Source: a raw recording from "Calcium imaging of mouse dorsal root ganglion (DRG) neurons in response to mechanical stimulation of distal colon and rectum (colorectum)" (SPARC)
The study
The authors image whole DRGs, still connected ex vivo to the colorectum, to characterise how colorectal sensory neurons respond to mechanical and chemical stimuli and where they lie in thoracolumbar and lumbosacral ganglia.

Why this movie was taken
It is one of many recordings across mice, ganglia and stimuli, not chosen for what it shows. It films the S1 DRG of a male mouse, 23 weeks, zymosan group (not explained in the record). VGLUT2 neurons express GCaMP6f (brighter when calcium rises); widefield. The file name suggests graded colorectal distension (15 to 60 mmHg steps), but this is not certain and onset times are not recorded. Only a small share of a ganglion's neurons serve the colon. Top: fluorescence as deposited, reduced in size. Bottom: same field, aligned, each spot's rise over baseline relative to its surroundings (black none, white 6%), lightly smoothed; it hides whole-field changes, and movement, focus shifts, debris or dust can light it up. 175 frames, one in 12 kept, 0 to about 35 s (timed from this mouse's other recordings); brief events can be missed. Scale not recorded.

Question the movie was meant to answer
Do any neurons in this ganglion change their calcium signal during the recording, and if so which, when and for how long?

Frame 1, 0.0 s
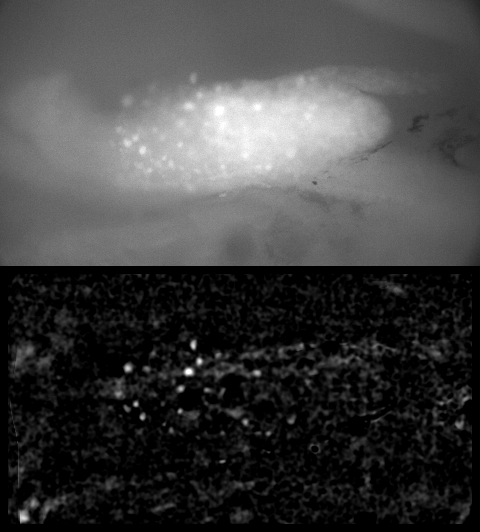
The S1 ganglion holds the cell bodies of sensory neurons, each with one axon branch running out to the periphery and another into the spinal cord. In mice, lumbosacral colorectal afferents travel mainly in the pelvic nerve. Stretch of the gut wall opens mechanosensitive channels in their endings, and spikes that reach the soma let calcium in through voltage-gated channels, which GCaMP6f reports. The experiment probably tests which somata respond to graded distension; most neurons here serve other targets and should stay quiet. Zymosan in the colon is used elsewhere to sensitise these afferents, but its role here is not stated.

The ganglion glows broadly, with round somata resolved best toward one end and along one margin. This glow sums resting GCaMP and out-of-focus cells, so a bright soma need not be active. About a dozen somata, however, already sit above their own baseline, most strongly a small group along the upper margin and others in the sparser end, while most of the ganglion shows no such rise. Their calcium may be elevated by ongoing or recent firing, but early bleaching or a focus shift could also make them start high. Whether they decay separately or together will help decide. Patches outside the ganglion are probably tissue movement.

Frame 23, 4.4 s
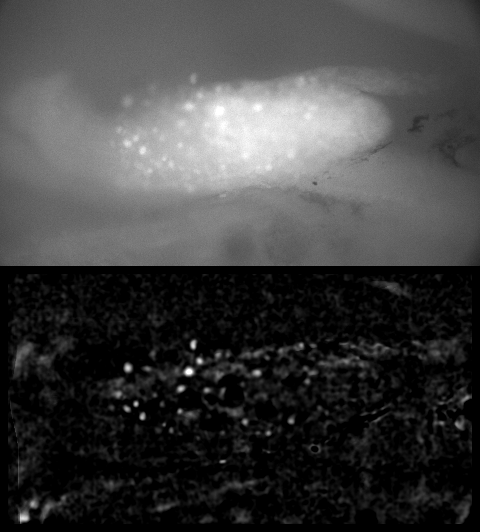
No neuron clearly switches on or off over these 4.4 s. The somata that started above baseline, including the strongest along the upper margin and the cluster in the sparser end, hold almost the same level throughout, and the faint extra spots elsewhere in the ganglion are no stronger than the background flicker.

This steadiness argues against the tail of a brief burst fired before the recording. In other neurons, GCaMP6f signals after a few spikes usually fall within a second or two, though large somata can clear calcium more slowly. Sustained firing could hold calcium up, as slowly adapting afferents do during maintained stretch, but nothing here shows that the colon is distended. Structures without neurons, such as the ring around a dark speck and tissue edges outside the ganglion, are equally constant. That makes a fixed position or focus offset from baseline a strong alternative, so these cells cannot yet be called responders.

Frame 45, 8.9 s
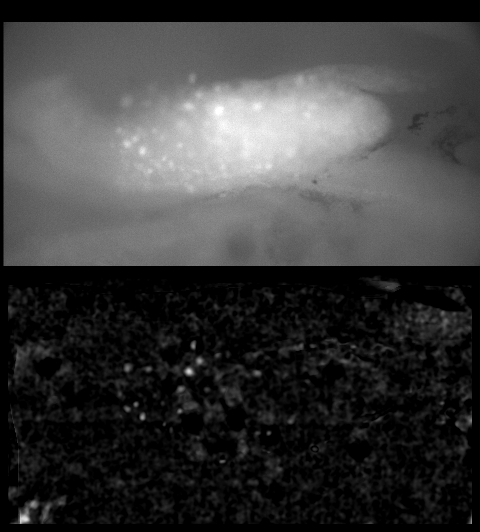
The whole preparation begins to be pulled at about 6.3 s, mostly within the next second, and then creeps further until 8.9 s; no neuron convincingly switches on. As the ganglion shifts, the somata that began above baseline dim almost together. The outlying cell beyond the sparser end and several in the dense body fade most, while the strongest soma near the upper margin and its close neighbour hold up better.

The ring around the dark speck and the ganglion's margin, which have no calcium response to lose, fade over the same seconds, and the somata look softer. This strengthens the earlier suspicion that much of the starting elevation was a position or focus offset, although real decay in some cells cannot be excluded.

The pull probably marks the colorectum filling at the first distension step and tugging on the attached nerves. Another distension recording of this ganglion begins with the same slow pull, at about 6.0 s, whereas its shear recordings show only brief, smaller shifts. If so, stretch-sensitive neurons should respond from now on. New signal beyond the ganglion is tissue displacement.

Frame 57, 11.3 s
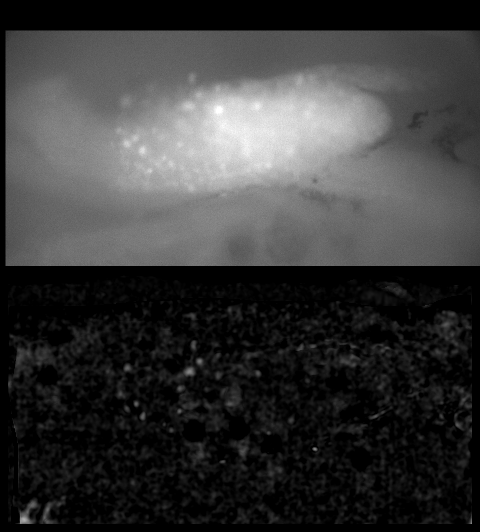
No neuron switches on in these 2.4 s, and the somata that began above baseline keep fading while the preparation is drawn slowly further, by now about a tenth of the ganglion's length. The strongest soma near the upper margin and its neighbour, which held up better before, now dim too, as do the cells of the sparser end. Their slow, shared decline during continued movement looks more like a changing focus than neurons ending their firing one by one, although calcium slowly clearing from a few of them cannot be ruled out. Such creep is what a soft gut wall still filling under constant pressure would probably produce.

The dark speck, which is not a neuron, supports a focus change: it softens while its ring in the rise map turns into a compact bright point, so that new point is not a responding cell. A diffuse patch in the dense body, clearest around 10.5 to 10.9 s, is not a deep neuron either: it stays still in the optics while its dark partner travels with the tissue, as the shadow of dust does. If the colon is being stretched, no resolved soma shows a clear response yet.

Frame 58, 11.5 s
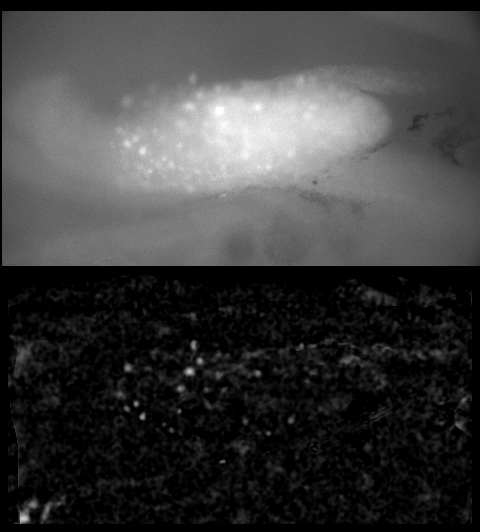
No neuron convincingly fires here; the ganglion abruptly springs back within about 0.2 s, undoing about two thirds of the pull. It had been held away from rest for 5.0 s, and published work with this kind of preparation distends the colorectum in 5 s steps from 15 to 60 mmHg (PMC6513768), so the return probably marks the end of the first step as the colon empties and tension on the nerves drops.

The same somata that had been fading regain signal together: the strongest cell near the upper margin and its neighbours, the outlying cell, the sparser-end cluster, and a few in the dense body. GCaMP6f can rise this fast after a burst of spikes, but a shared volley would have to recruit just these cells at the moment of release.

The non-neuronal dark speck sharpens at the same time and its false bright point disappears, so focus or position is the simpler explanation. The dust shadow in the dense body also vanishes. This reversal further weakens the idea that the earlier fading was calcium clearance, though a small response hidden beneath the movement cannot be excluded.

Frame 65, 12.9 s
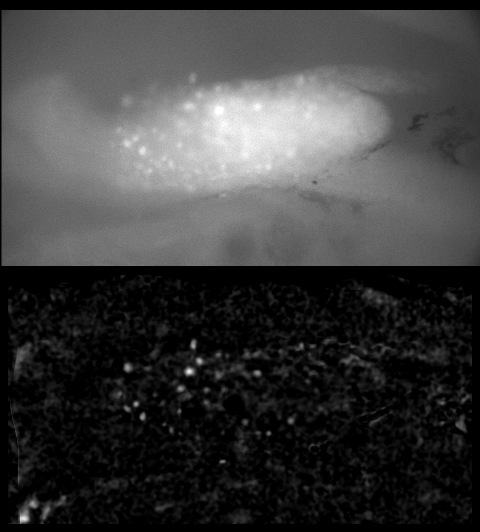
No neuron switches on or off over these 1.4 s. The ganglion settles near the position it snapped back to, and the same somata keep their regained signal and strengthen slightly together: the strongest cell near the upper margin and its neighbours, the outlying cell, the sparser-end cluster and the few in the dense body.

This tests the idea of a shared volley at the moment of the snap. After a short burst, GCaMP6f in these cells should probably have begun to fall by now, at different rates in different somata; in DRG somata it usually recovers within one to two seconds (PMC6513768). Instead they rise a little in step as the tissue settles, in much the same pattern as at the start, as do the tissue edges. A restored focus explains this most simply, although sustained firing that maintains calcium is not excluded.

The faint band along the upper margin follows the ganglion's edge rather than separate cell bodies, so it is probably residual displacement. This is probably the pause after a distension step, and no resolved soma shows an after-response to it.

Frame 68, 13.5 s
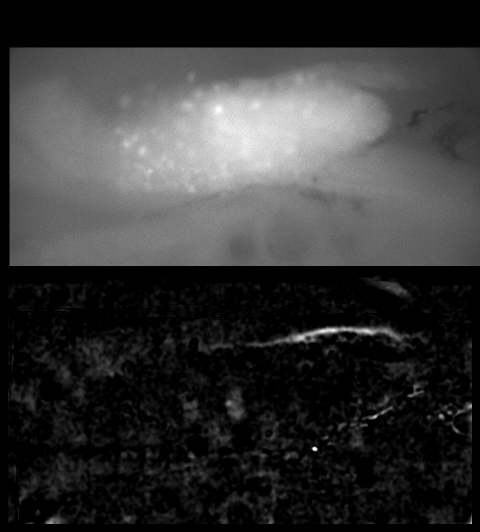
The colorectum probably receives its second distension step: the ganglion is pulled away from rest abruptly, mostly between 12.9 and 13.5 s and well over half as far again as the first time, and no neuron convincingly switches on. The somata that had held steady lose most of their apparent rise by 13.3 s and nearly all of it by 13.5 s: the strongest cell near the upper margin and its neighbours, the outlying cell, the sparser-end cluster and those in the dense body.

Calcium clearance should differ between somata of different size and load, and would rarely end in step within about half a second. The cell bodies also soften, and the non-neuronal dark speck blurs and turns into a false bright point again, so the tissue has most likely left focus. The two somata that held up best in the first pull fade with the rest, which weakens the case that they were firing.

The diffuse dust shadow in the dense body returns with displacement, and the bright arc is the ganglion's displaced edge. Real responses could be hidden while focus is lost.

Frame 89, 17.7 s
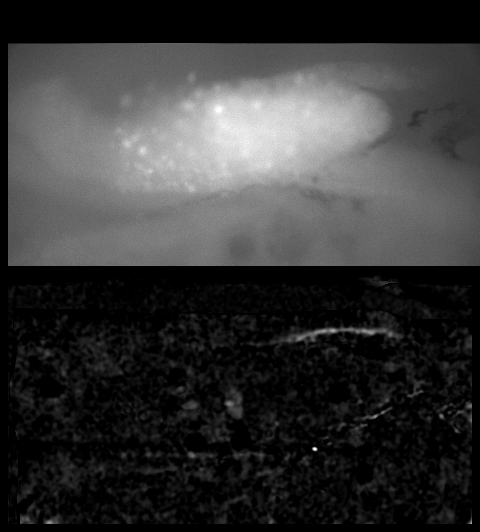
No neuron convincingly switches on over these 4.2 s of probable maintained distension; the ganglion stays displaced and, after a small peak near 13.9 s, only creeps about an eighth of the way back. The arc at its upper edge weakens gradually, and the somata look slightly crisper by 17.7 s, so tension on the tissue eases a little while the pull is held. A gut wall relaxing under steady pressure could do this, but that is a guess.

The somata that lost their signal as the pull began stay near baseline, while the dark speck's false bright point persists. This again ties their apparent activity to position or focus. A slowly adapting colorectal afferent should probably keep firing through such a hold, and none appears among the resolved somata.

The diffuse patch in the dense body, its brighter edge and the fainter spot beside it hold nearly steady. They sit where dust shadows appear whenever the tissue is displaced, so they are not candidate neurons.

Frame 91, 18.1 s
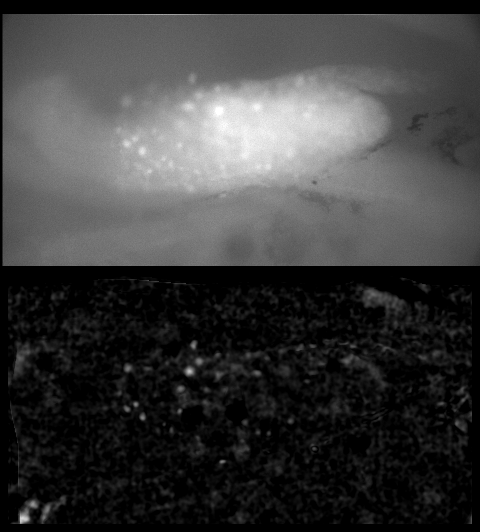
The ganglion springs back towards its resting position within about 0.4 s, and no neuron shows a separate calcium response. The familiar somata regain their signal together, partly by 17.9 s and more fully by 18.1 s: the strongest cell near the upper margin and its neighbours, the outlying cell and the sparser-end cluster. Meanwhile the non-neuronal dark speck sharpens, its false bright point shrinks to a faint ring, and the ganglion's edge arc almost disappears, so restored focus remains the simplest cause. The dust shadow in the dense body fades as the tissue returns.

This pull also lasted about 5.0 s. Two holds of the same length, the second larger, fit two ascending pressure steps better than spontaneous motility: migrating complexes in isolated mouse colon come tens of seconds to minutes apart (PMC4021129). The release therefore probably marks the colon emptying after its second step. A weak response synchronized with the movement could still be hidden.

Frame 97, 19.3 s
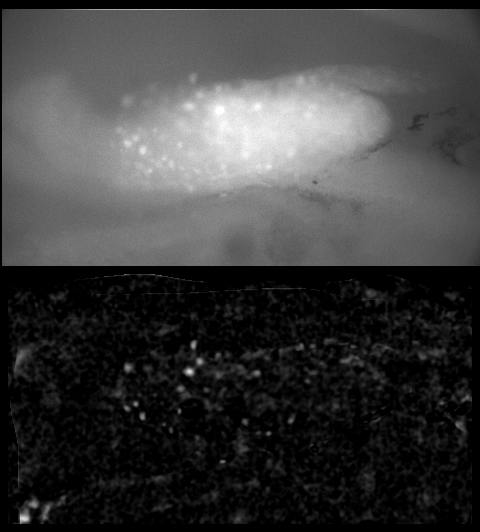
No neuron switches on or off over these 1.2 s; the ganglion settles near its resting position and the same somata hold the level they regained at the release. The strongest cell near the upper margin, its neighbours, the outlying cell and the sparser-end cluster stay steady. A few somata in the dense body stand out slightly more from 18.3 s onward, while the ring around the non-neuronal dark speck fades almost to background, so the last part of the refocusing probably explains both.

This is the second plateau after a release, and it involves the same cells without any decay. Spikes triggered by each movement would probably leave transients that start to fall within about a second, at different rates in different somata. Steady tonic firing remains possible, but nothing seen requires it. The tissue patch beyond the ganglion that weakens by 19.3 s contains no resolved somata and is probably residual displacement.

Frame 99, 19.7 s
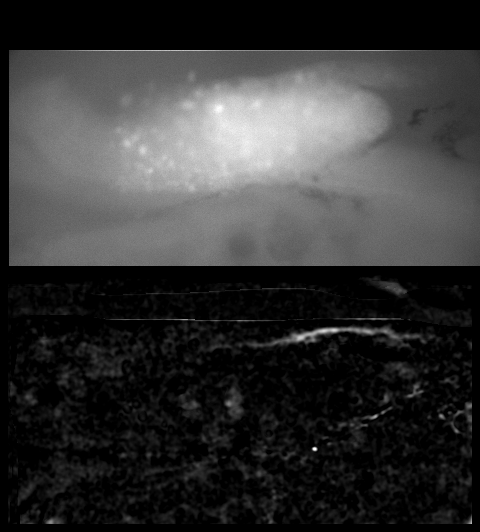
The colorectum probably receives its third distension step: the ganglion is pulled from rest within 0.4 s, faster than before, and no neuron convincingly switches on. The cells that formed the steady plateau lose their apparent rise in step: the strongest soma near the upper margin, its neighbours, the outlying cell and the sparser-end cluster are dimmer by 19.5 s and near background by 19.7 s. Over the same two steps the ganglion's edge arc grows, the non-neuronal dark speck blurs and its false bright point returns, so lost focus explains the fall better than calcium clearance.

The dust shadow in the dense body reappears with the displacement, as it must.

The pauses between pulls are about equal too, roughly 1.5 s, which suits a timed pressure protocol. Another distension recording of this ganglion repeats the schedule, while its shear recordings do not, so steady bath perfusion is an unlikely source. An afferent with a higher threshold might be recruited only now, but a response at the moment of movement would be hard to see.

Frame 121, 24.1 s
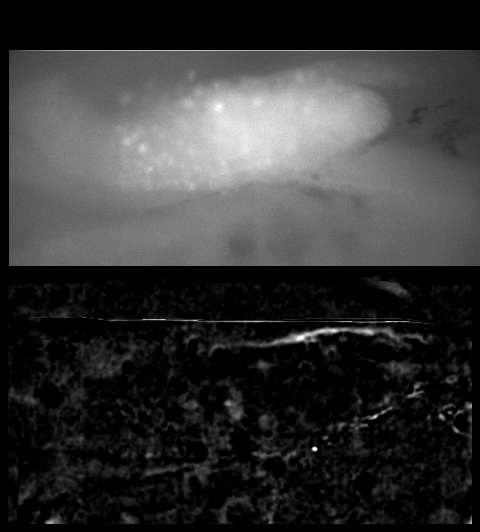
One neuron switches on while the tissue is held still. A soma-sized site below the upper margin begins to brighten at about 22.9 s and by 23.3 s has risen some 2 to 3% relative to its surroundings, then holds that level to 24.1 s. Position and focus hardly change over these frames, and no control site nearby rises, so calcium entering during spiking is the likeliest cause. It lies beside, not on, a familiar soma that stays dim. Its blurred, broad outline suggests a neuron out of the focal plane.

The rise comes about 3.5 s into the third hold rather than at its start, so it does not look like a direct stretch response. In another recording of this ganglion a neuron at the same place brightens about 4 s before any movement of the tissue, so spontaneous firing is at least as likely.

The other familiar somata stay near background, while the edge arc, the dark speck's false bright point and the dust shadow hold almost constant; the ganglion shows no creep back. A second faint spot, deeper in the dense body, appears at 24.1 s and remains barely above flicker.

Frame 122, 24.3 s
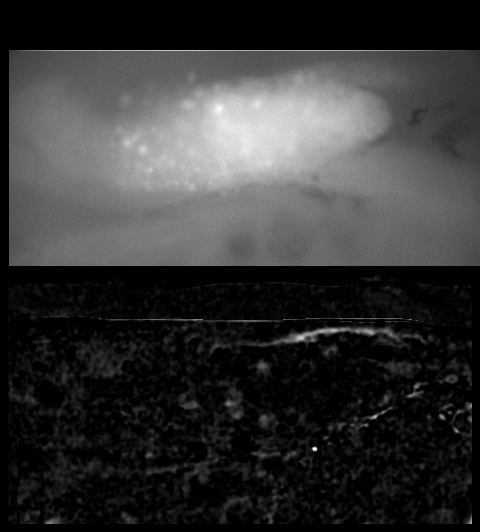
The neuron below the upper margin keeps its raised calcium over this 0.2 s, and no other cell clearly switches on. The ganglion shifts only slightly and its edge arc weakens a little, so release from the third hold may be starting. Focus has not recovered: the non-neuronal dark speck keeps its false bright point, and the familiar somata, including the strongest near the upper margin and the sparser-end cluster, stay near background. A cell that is bright while these are blurred away is unlikely to owe its signal to sharper focus, so continued spiking or slow calcium clearance fits best.

The faint spot deeper in the dense body persists at about the same level, slightly over 1% above its surroundings. It could be a brief, weak response of a second neuron, but it is too small and too short so far to count.

The patch beyond the ganglion that fades sharply contains no resolved somata, so it is probably displaced tissue.

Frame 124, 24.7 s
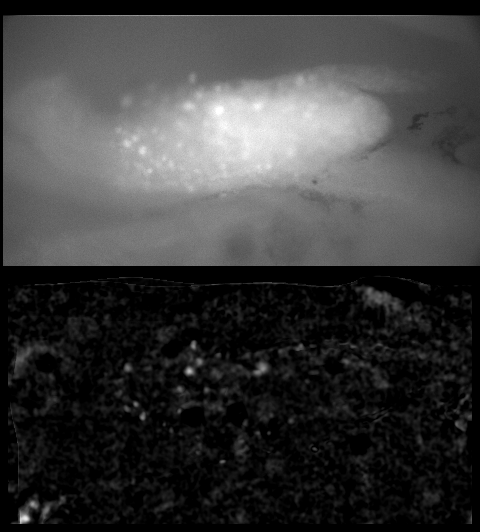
The responding neuron below the upper margin outlasts the ganglion's return to rest. It rose while the tissue was held displaced, and at 24.5 and 24.7 s it remains bright as the focus changes around it, so a real and sustained calcium rise from repeated spiking is now the best explanation. The familiar soma touching it regains its own focus-dependent signal at the same moment and adds to the combined spot. Nothing here shows that the neuron serves the colon, and its rise did not follow the onset of the pull.

The second faint spot in the dense body is still visible at 24.5 s, when the dust shadow has largely gone, and weakens by 24.7 s. It did not appear in the earlier holds. A short burst in a dim neuron could fade this fast, but so could refocusing, so it stays unconfirmed.

The strongest soma near the upper margin, its neighbours, the outlying cell and part of the sparser-end cluster regain signal together as the dark speck sharpens and its false bright point shrinks to a ring, which again fits restored focus.

The release ends a third hold of 5.0 s, as expected of a third distension step.

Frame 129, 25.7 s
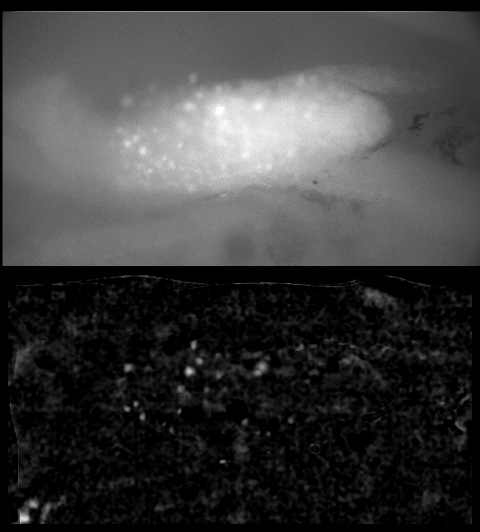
The neuron below the upper margin keeps its calcium signal while the ganglion lies almost still, and no other neuron convincingly joins it. Over this second it stays 3 to 3.5% above its surroundings without decay beyond flicker, about as bright in the map as two of the familiar cells near the upper margin though weaker than the strongest. It was not raised in the pauses after the earlier releases, when the tissue lay at almost the same position; the familiar somata are slightly dimmer than they were then, so better focus cannot explain the rise. A single brief burst would probably have begun to fade by now, so continued spiking or slow calcium clearance fits better.

The rise looks like two touching spots because the neuron lies against a familiar focus-dependent soma, which has been visible at every rest since the start; a second active cell is not needed.

The familiar somata stay level as in the previous plateaus, and the dark speck keeps only a faint ring, so focus is largely restored. With the colon probably between steps, firing that continues through the pause is not driven simply by stretch.

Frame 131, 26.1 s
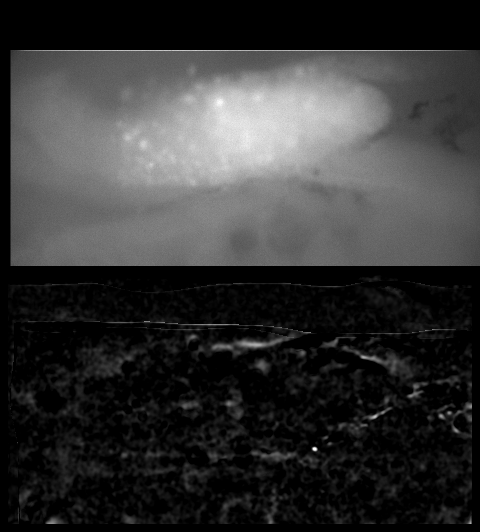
The active neuron below the upper margin keeps much of its calcium signal through a fourth pull, probably the fourth distension step. By 25.9 s the familiar somata are already dimming while it holds up best. At 26.1 s, with the ganglion displaced further than in any earlier pull, the strongest soma near the upper margin, the outlying cell and the sparser-end cluster are near background, yet the neuron remains as a weaker, softer spot. Blur probably accounts for most of its dimming, since the dark speck's false bright point returns in the same steps. The familiar soma touching it is lost with the other focus-dependent cells.

No such spot stood out early in the previous pull, which favours a real rise sustained by spiking or slow calcium clearance. The neuron does not brighten as the pull begins, so stronger stretch does not visibly add to its firing.

The dust shadow in the dense body returns with displacement, as before.

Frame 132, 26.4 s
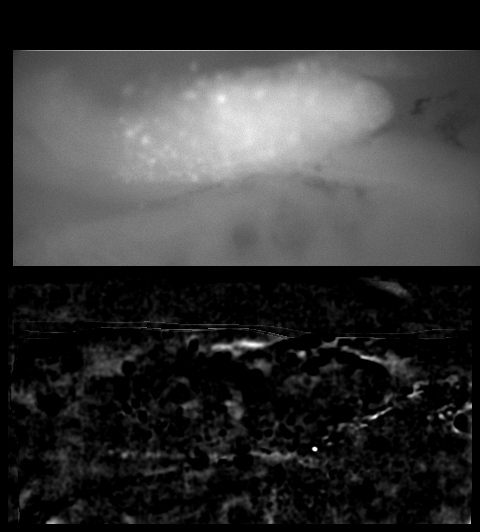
No neuron switches on as the ganglion is carried slightly further from rest, the last part of the fourth pull. The active neuron below the upper margin loses its compact shape but not its level: it is now a broader, softer patch, still clearly above what this site showed in the second hold and early in the third. Blur explains the change better than calcium clearance, because rounded gaps deepen across the sparser end, where sharp somata drop below their own baseline, and the dark speck keeps its false bright point. Its calcium is therefore probably still raised, though how much cannot be read while focus is lost.

A small soma-sized spot near the upper margin, further toward the dense end, becomes clearer. It was already faintly present, and it strengthens together with the ganglion's edge arc, so displacement probably explains it. A real response would have to outlast refocusing.

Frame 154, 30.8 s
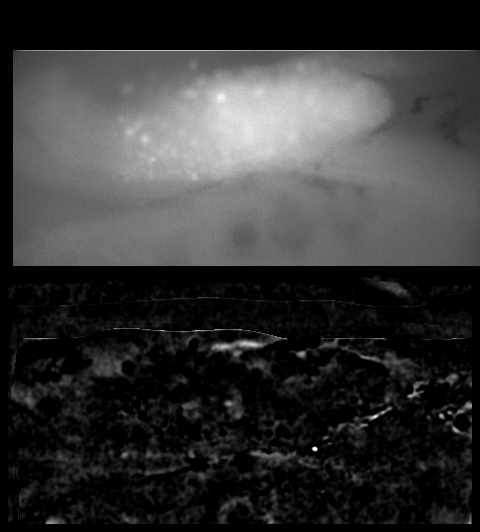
No new neuron convincingly switches on over these 4.4 s; the ganglion is held in its most displaced position, probably the highest pressure step. The familiar somata, including the strongest near the upper margin and the sparser-end cluster, stay near or below baseline, while the dark speck's false bright point persists.

The active neuron below the upper margin remains a faint, diffuse patch. It stays roughly 1.5 to 2% above its surroundings, some four times the flicker at this site and well above its level in the second hold, so its calcium is probably still raised behind the blur. It shows no growth during the hold, and no other resolved soma joins it. High-threshold colorectal afferents would be expected to fire at such pressures, but few colorectal somata lie in S1 (8% of those found in one survey, PMC6513768), and any out of focus could be missed.

The small spot on one side of the dense-body patch becomes slightly more distinct, as in both previous holds; it belongs to the dust shadow. At 30.8 s the ganglion has not measurably moved from its held position.

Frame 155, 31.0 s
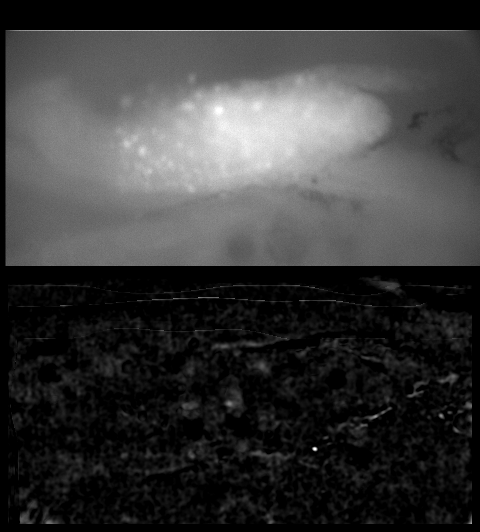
The fourth release is under way after a hold of 5.0 s, and the active neuron below the upper margin becomes compact again at about the same level while the ganglion moves partway back towards rest. The sparser-end somata, which had fallen below their own baseline, return to about baseline, and cell bodies across the ganglion look crisper, so focus is recovering. The recovery is incomplete: the non-neuronal dark speck keeps its false bright point, and the strongest soma near the upper margin is sharper but shows no clear rise yet.

The neuron stands out before the focus-dependent cells return, as it did during the previous hold and release, so it still holds calcium that they lack. Calcium had therefore not fully cleared during the hold; blur spread the signal out. Persistence once the others refocus would further support sustained calcium.

The small spot beside the dense-body patch remains, so it is still tied to displacement.

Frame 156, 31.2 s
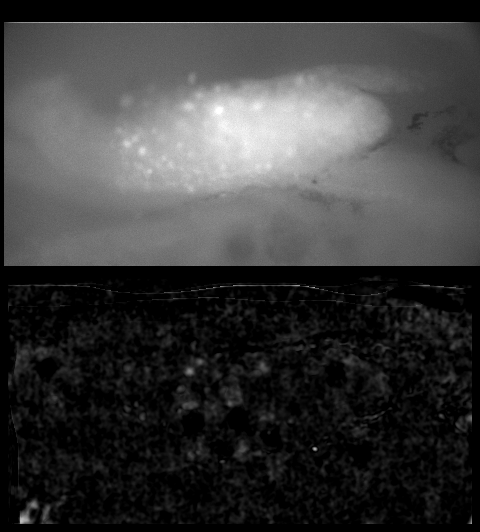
The active neuron below the upper margin keeps its signal as the fourth release nears completion. It stays about as strong while the focus-dependent cells return around it: the strongest soma near the upper margin and its neighbour reappear together within 0.2 s, and a few sparser-end somata regain a faint rise. Their shared, abrupt return again fits refocusing better than a volley of spikes, because the ganglion's edge arc nearly vanishes and the non-neuronal dark speck's false bright point shrinks over the same step.

Sustained calcium in this one neuron, probably from repeated spiking or slow clearance, therefore remains the best reading: it rose without movement and has not followed the movement since. One step is too short to show a decay. The colon is probably emptying again, so if stretch were driving the neuron its calcium should soon fall; an intrinsic bout of firing need not stop with the release.

The small spot beside the dense-body patch largely fades on release, as its predecessors did, because it belongs to the dust shadow.

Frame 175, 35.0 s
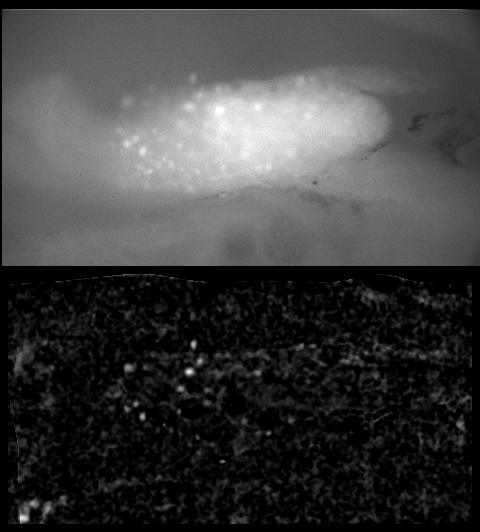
The pulling has stopped and the ganglion creeps slowly back to rest. No neuron switches on, and the active neuron below the upper margin slowly loses its calcium. By 31.8 s refocusing is essentially complete: the outlying cell and sparser-end somata regain their rise, and the dark speck's false bright point becomes a faint ring. These cells, with the strongest near the upper margin, then hold or strengthen slightly for about 3 s, which again fits restored focus rather than decaying spike bursts.

The neuron stays some 2 to 3% above its surroundings to about 33.5 s and falls to about 1% by 35.0 s. The smaller spot left at the end is the familiar soma beside it. This cell fades while its focus-dependent neighbours do not, so calcium clearance after a bout of firing lasting 10 s or more is likelier than residual settling.

An ex vivo protocol of four 5 s steps (PMC6513768) would end here, which explains why no fifth pull comes. Firing that began late in the third step and faded some seconds after the fourth does not track distension closely, so spontaneous activity remains the likelier source.

